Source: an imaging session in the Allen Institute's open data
# One picture loses its hold on the somatostatin cells of visual cortex

For the first few minutes of this session, one photograph dominated a patch of inhibitory neurons in a mouse's primary visual cortex. It drove them four times as hard as the other seven photographs did on average, and seven of the ten responsive cells preferred it. Half an hour later it was the favourite of none. The cells had not tired, for they answered the other pictures, taken together, as well as before. Nor was the faded picture powerless: on the few occasions when the mouse roused, it again drove about half the cells strongly.

Over seconds, the same cells changed in the opposite direction. Most answered the first few repeats of a picture more strongly and sooner than its first flash. The activity of these cells therefore depended on which picture was showing, on its history over both seconds and minutes, and on the state of the animal.

## The cells and the experiment

Somatostatin (Sst) cells are one of the main classes of inhibitory neuron in the cortex. It is known from other work that those in the upper layers collect excitation from many nearby pyramidal cells and return inhibition to their dendrites. They also inhibit, and are inhibited by, a second class of interneuron, the VIP cells. Their activity is thus both a summary of local excitation and a brake on it.

Here 13 Sst cells carrying the calcium indicator GCaMP6f were imaged 275 micrometres deep, roughly in lower layer 2/3, in a six-month-old male. The mouse had learned to report picture changes using a different set of photographs, and had met the present eight in four earlier sessions. They were recent acquaintances. On this day it only watched, with no lick spout and no reward.

For an hour, a picture flashed for a quarter of a second every three quarters of a second. Each picture repeated about twelve times, a run called an encounter here, before another replaced it. There were 354 changes, and 190 flashes were skipped. Five minutes of grey screen came before and after, and ten showings of a 30-second film ended the session. The mouse mostly sat still.

A response below means the rise in a cell's fluorescence after a flash, as a percentage of its resting brightness, which includes much background light. Pictures go by their catalogue numbers. Their contents were not available, so nothing can be said about which features mattered.

## Ten cells wait for particular pictures

Ten of the 13 cells were driven by the flashes, beginning about 80 milliseconds after onset. These "picture cells" were almost silent on the grey screen, with one sizeable burst among them in ten minutes.

All ten were selective. Each had between one and four pictures that drew at least half its best response, and two cells typically agreed only loosely in their preferences (median correlation 0.22). From a single flash, their joint activity identified the picture 57% of the time in held-out encounters, against 12.5% by chance. They did agree on what to ignore. Picture 62 drew a mean response of 0.7%, against about 8% for the four best pictures, and came last or next to last in nine cells.

Cells that pooled all their neighbours equally would have similar preferences. These more probably sample different sets of pyramidal cells, or different parts of the visual field.

## One picture fades within twenty minutes

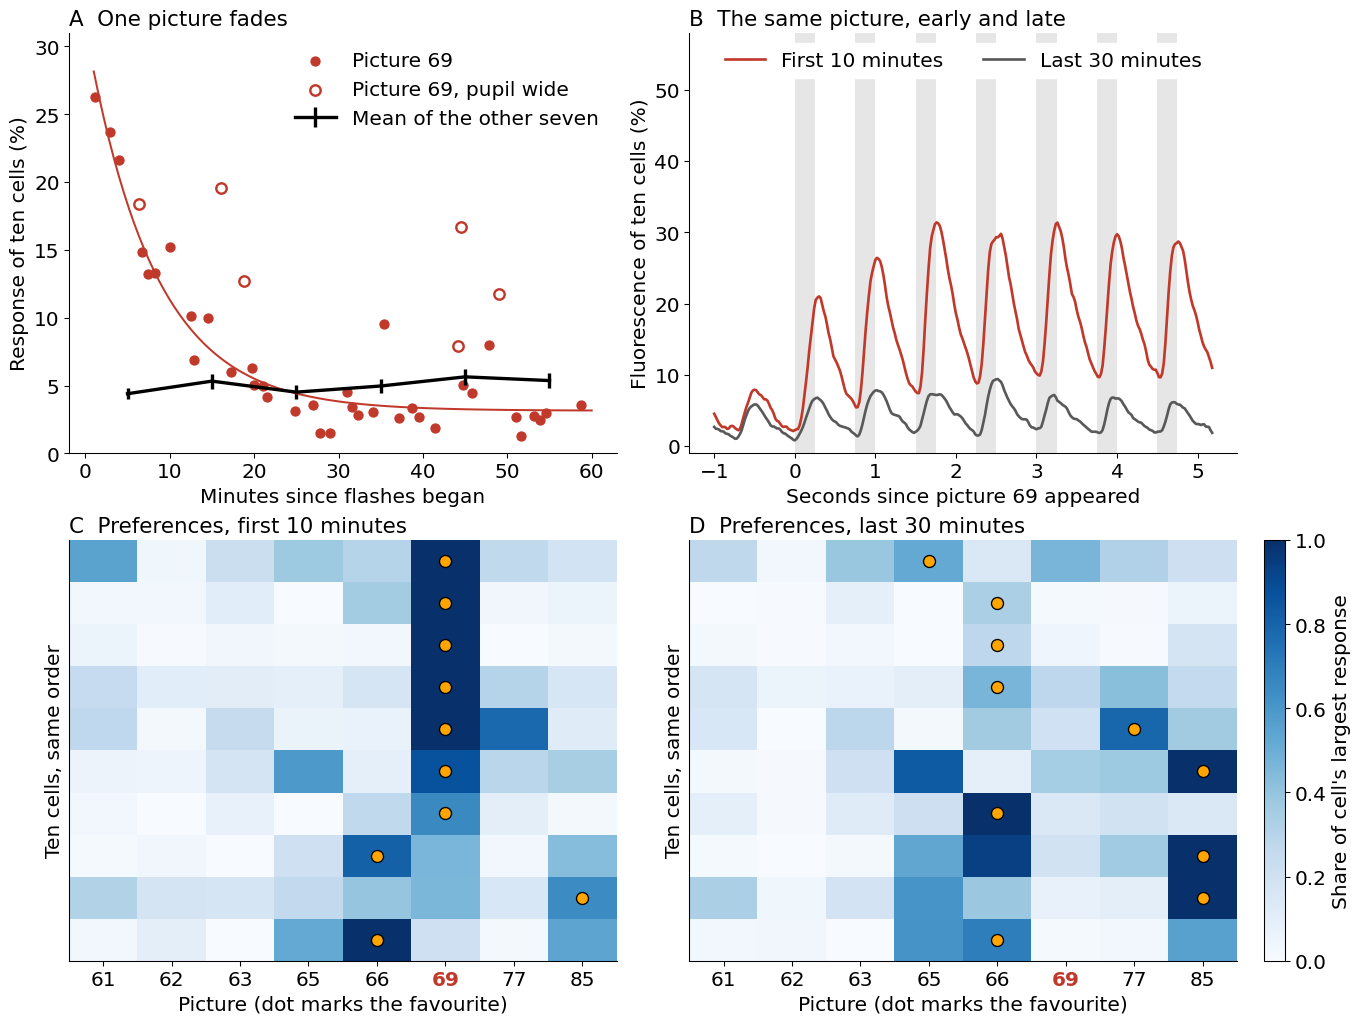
On its first encounter, picture 69 drew a mean response of 26% from the ten cells, the largest of any encounter in the hour. The next two drew 24% and 22%, and the decline continued to a floor near 3% (panel A). While the mouse was calm, the fall followed an exponential with a time constant of 8 minutes (95% interval 6 to 10). Most of it was over after some 200 flashes of that picture, though exposure cannot be separated from elapsed time.

Between the first ten minutes and the last thirty, the response to picture 69 fell from 18.3% to 4.9%, with first flashes and repeats both affected (panel B). The mean for the other seven pictures held up, at 4.4% early and 5.3% late (4.7% in a calm mouse). All ten cells shared the loss for picture 69, which ranged from 53% to 99% of their early response. The neuropil, the surrounding mesh of Sst axons and dendrites, lost two thirds of its response too, so the change probably extended beyond these ten cells. Pauses of up to four minutes between encounters brought no detectable recovery.

The dull explanations fit poorly. The focal plane did appear to drift, since some cells dimmed and others brightened. But drift cannot single out a picture, and the three cells that brightened by about half still lost 58 to 78% of this response. With the mouse still, and pupil size and eye position held within narrow limits, the fall was steeper, from 18.6% to 2.9%. The cells also stayed healthy. One went from 75% on its first encounter to 2% in the last half hour, and then gave its largest signal of the day to the film.

Picture 69 was not quite alone. The weak responses to pictures 61 and 62 also shrank, by about 40% and 60%, though from far lower starting points.

In other work, repetition lowers firing in monkey visual cortex in a way that is specific to the stimulus and persists for minutes (Peter et al., 2021). In mice, however, layer 4 Sst cells become more active as a grating grows familiar over days (Hayden et al., 2021). The fading here runs against that trend, on a shorter timescale. Because it was shared across cells and spared most of their other responses, its likely site is their input. One guess is that picture 69 initially set off a strongly self-exciting group of pyramidal cells, and that modest weakening within this group removed most of its output. Why this picture was singled out is unknown. It was shown no more often than the others.

## The cells change favourites, then settle

The fading redrew the preferences of the population (panels C and D above). Eight of the ten cells had a different favourite in the last half hour than in the first ten minutes, where chance variation would give about three. The seven that began with picture 69 scattered to four different pictures.

This was not a general wandering. A cell's early and late profiles across the eight pictures correlated at a median of only 0.51, but at 0.87 with picture 69 left out. Between the last two quarters of the hour, the full profiles correlated at 0.93. Some responses grew. That to picture 85 rose from 5.2% to 9.0%, although this rise is hard to separate from changes in pupil, gaze and focus.

The simplest reading is that each cell has a fairly stable preference of its own, at first overlaid by a large input common to all. As that faded the cells grew less alike, with the typical correlation between two cells' preferences falling from 0.60 to 0.32.

## Arousal favours some pictures, including the faded one

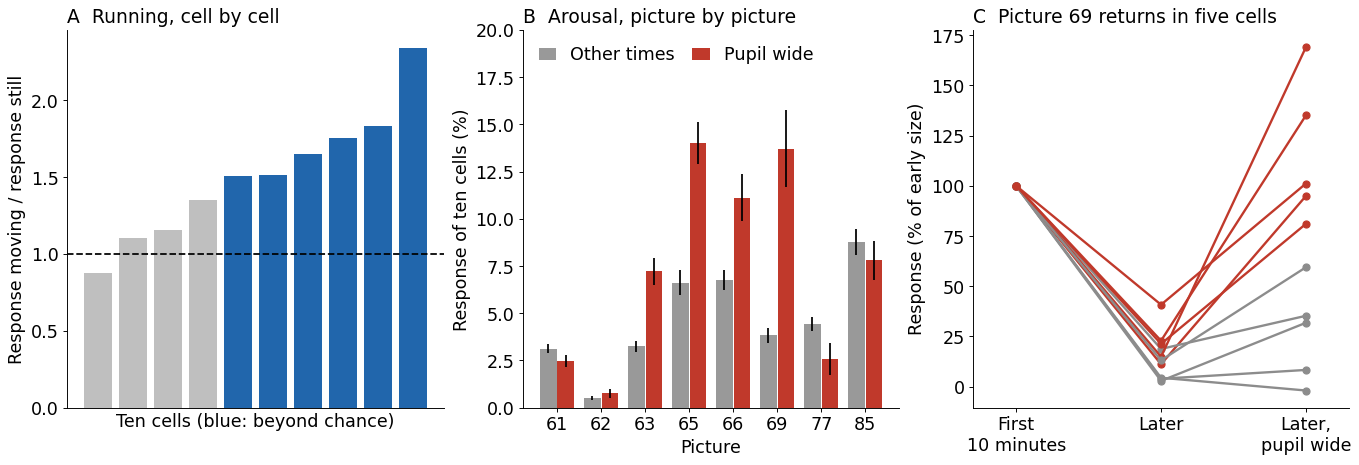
The mouse moved during only 3% of flashes, in 27 short bouts averaging about 3 centimetres per second. Even this raised responses by a median factor of 1.5, compared with the same picture at a similar time in a still animal. Six cells gained reliably, by factors of 1.5 to 2.3. The other four lay between 0.9 and 1.4, and none was reliably suppressed (panel A).

Movement did little without a picture. During 37 seconds of running in the final grey period, no picture cell's mean fluorescence shifted by more than 2 percentage points. The most affected cell gained 14 points during the flashes and 1.6 on grey. In other work, locomotion excites Sst cells even on a grey screen, though not in darkness (Pakan et al., 2016; Dipoppa et al., 2018). The running here may have been too slow and brief to show that.

The surprise is that the boost depended on the picture (panel B, which covers the time after minute 15). When the pupil was wide, more than about a quarter above its median diameter, responses to pictures 63 and 65 doubled and that to picture 66 rose by about two thirds. Pictures 61, 77 and 85 gained nothing, although 85 was among the most effective. For pictures 63, 65 and 69, responses followed the pupil even when the wheel was still.

Gaze mattered too. In a calm mouse, picture 85 drew about 4% with the eye turned one way and 12% with it turned the other. The eye also shifted with arousal, which may explain the results for pictures 61 and 77, but probably not the whole difference between pictures.

The faded picture gained most. After minute 15 it drew 13.7% in five encounters with a wide pupil, against 3.8% in the other 27. Three of the five came after minute 40, long after the decline had ended, and averaged 12%. The gain was uneven (panel C). Five cells reached at least 80% of their early response, while two stayed below 10%. Three of those five cells had brightened with the drift, which probably inflates their recovery.

The pathway from picture 69 to at least half the cells thus remained usable. A plausible mechanism is that fading leaves the pyramidal cells that feed them just under threshold, and arousal lifts some back over it. A uniform increase in the excitability of the Sst cells would not easily explain why picture 85 gained nothing. But picture 65, which never faded, gained three quarters as much as picture 69, so arousal may simply add a boost without undoing the fading.

## The first few repeats recruit the cells faster and more strongly

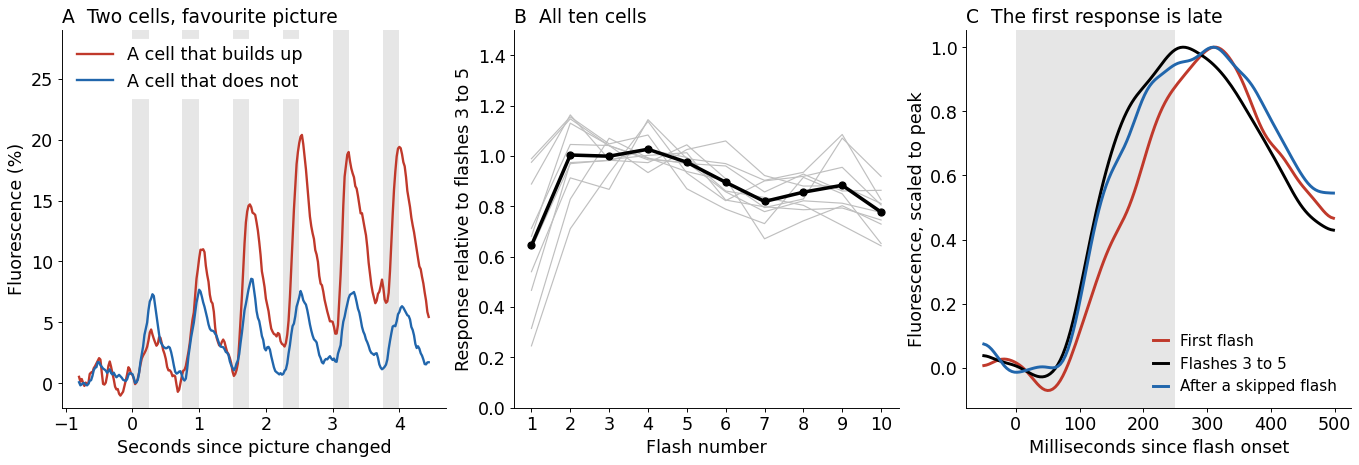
A change of picture is the event this mouse was trained to report, yet most picture cells preferred the next few flashes to the change itself. For a cell's effective pictures, the third to fifth flashes drew a median of 1.5 times the response to the first. Eight cells showed a reliable increase. The spread was wide: one cell quadrupled its response, another tripled it, and two were flat (panels A and B). Pictures differed too, with 1.8-fold growth for picture 66 and almost none for 63 or 77.

Most of the growth came by the second flash. After the fifth, responses sagged, losing about a fifth by the tenth. Averaged over all pictures and the ten cells, a new picture drew as much as the flash just before it, 4.9% in each case, and the most active cell gave it a quarter more.

The first response was slow, however. It reached half its height at 180 milliseconds, against 128 for the third to fifth flashes (panel C). A single repeat was enough to remove nearly all of that delay.

The build-up was much the same in a motionless mouse, and the pupil barely reacted to changes. Leftover calcium could exaggerate later responses, but it is not the whole story. After a skipped flash, fluorescence had returned nearly to rest, yet the next response was still fairly fast, at 132 milliseconds for the population and about 145 for the typical cell. In the two cells that built up most, it remained two to three times the size of a first response, although in several others the gap erased the gain. Some trace of the picture survives 1.25 seconds of grey.

The neuropil behaved differently. It showed no build-up, and answered a new picture about 50% more strongly than the flash before. With its glow left in the cells' signals, the growth is 1.3-fold and the delay 20 to 30 milliseconds. The effect may be strong in only some of the Sst cells in this tissue.

Excitatory synapses onto Sst cells are known to strengthen with repeated use, and Sst cells in visual cortex include both sensitizing and depressing kinds (Heintz et al., 2022). Such synaptic facilitation is a candidate here, if it can last over a second. Another is that a changed picture briefly recruits VIP cells, which hold the Sst cells back. Inhibition may thus reach pyramidal dendrites a little late when the picture changes, but there is no sign that its total falls.

## One cell fills the gaps

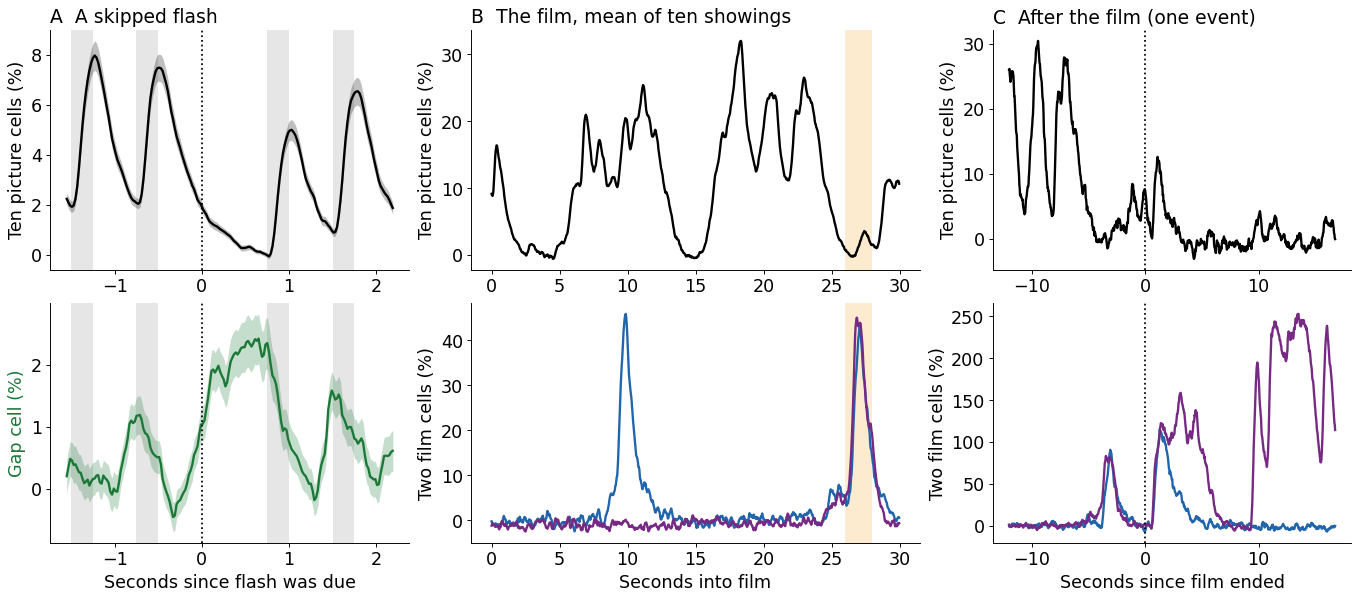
When a flash was skipped, the ten picture cells simply fell back to rest, with no sign of a response to the missing picture (panel A). That fits the usual division of labour in this task, in which familiar pictures engage Sst cells and omissions engage VIP cells (Najafi et al., 2025).

One cell did the reverse. With the neuropil's glow removed, it dipped slightly after flashes and climbed through the grey interval. When the flash failed to come it went on climbing, to about 2% above its usual level, until the next picture cut it off. The signal was small, but it rose on 69% of omissions, far beyond chance, and the neuropil around the cell showed nothing similar. It was stronger in the first half hour than in the second.

This "gap cell" need not be predicting anything. Its climb began before the flash was due, so release from inhibition after each picture would suffice. The pattern resembles that of VIP cells, and a guess is that this cell shares their inputs. Pictures did not always silence it, since it responded reliably to parts of the film.

## Two cells ignore the flashes and answer the film

The last two cells gave no appreciable response to any picture in 4,614 flashes. Yet in the film they were two of the three most reliable cells, with correlations between showings of 0.67 and 0.75. The other eleven cells ranged from 0.36 to 0.69, all above chance.

Whereas the picture cells were active through long stretches of the film, these two fired at only one or two moments (panel B). One burst about 27 seconds into every showing. The other, some 70 micrometres away, joined it in seven showings and also burst near 10 seconds in all ten. Around the 27-second mark the picture cells were nearly silent, averaging 1.4% against 10.7% over the whole film. The two film cells and the gap cell were also the ones that fired on the plain grey screen, with 20 sizeable bursts between them.

When the film ended, the screen apparently went dark, for stray light in the microscope fell and the pupil widened. Both film cells fired within about a second. One went on to reach 250%, the largest signal from any cell that day, in bursts that recurred until recording stopped 17 seconds later (panel C). This happened once, and the brain was moving at the time, so darkness is only a suspected cause.

These cells might respond to broad dimming, which brightness-matched photographs would scarcely provide. They might instead be released when other Sst cells fall quiet, but the burst at 10 seconds came while the picture cells were busy, which argues against that as the whole explanation. Inhibitory classes are known to contain molecular subtypes with different activity in the living brain (Bugeon et al., 2022). These three exceptions could belong to such subtypes, or be other cell types caught by the genetic label.

## What this patch of cortex suggests

This is one field of 13 cells in one mouse, with no pyramidal or VIP cells recorded, so every mechanism above is an inference. What the session shows directly is that Sst activity did not rise or fall with familiarity as a whole. It grew over the first second of an encounter and then sagged, collapsed over minutes for one picture while holding for most others, and rose with arousal for only some pictures. The average response across all pictures moved little over the hour and concealed nearly all of this. The most economical interpretation is that these cells follow particular groups of excitatory neurons, each with its own history and its own sensitivity to the animal's state and gaze.

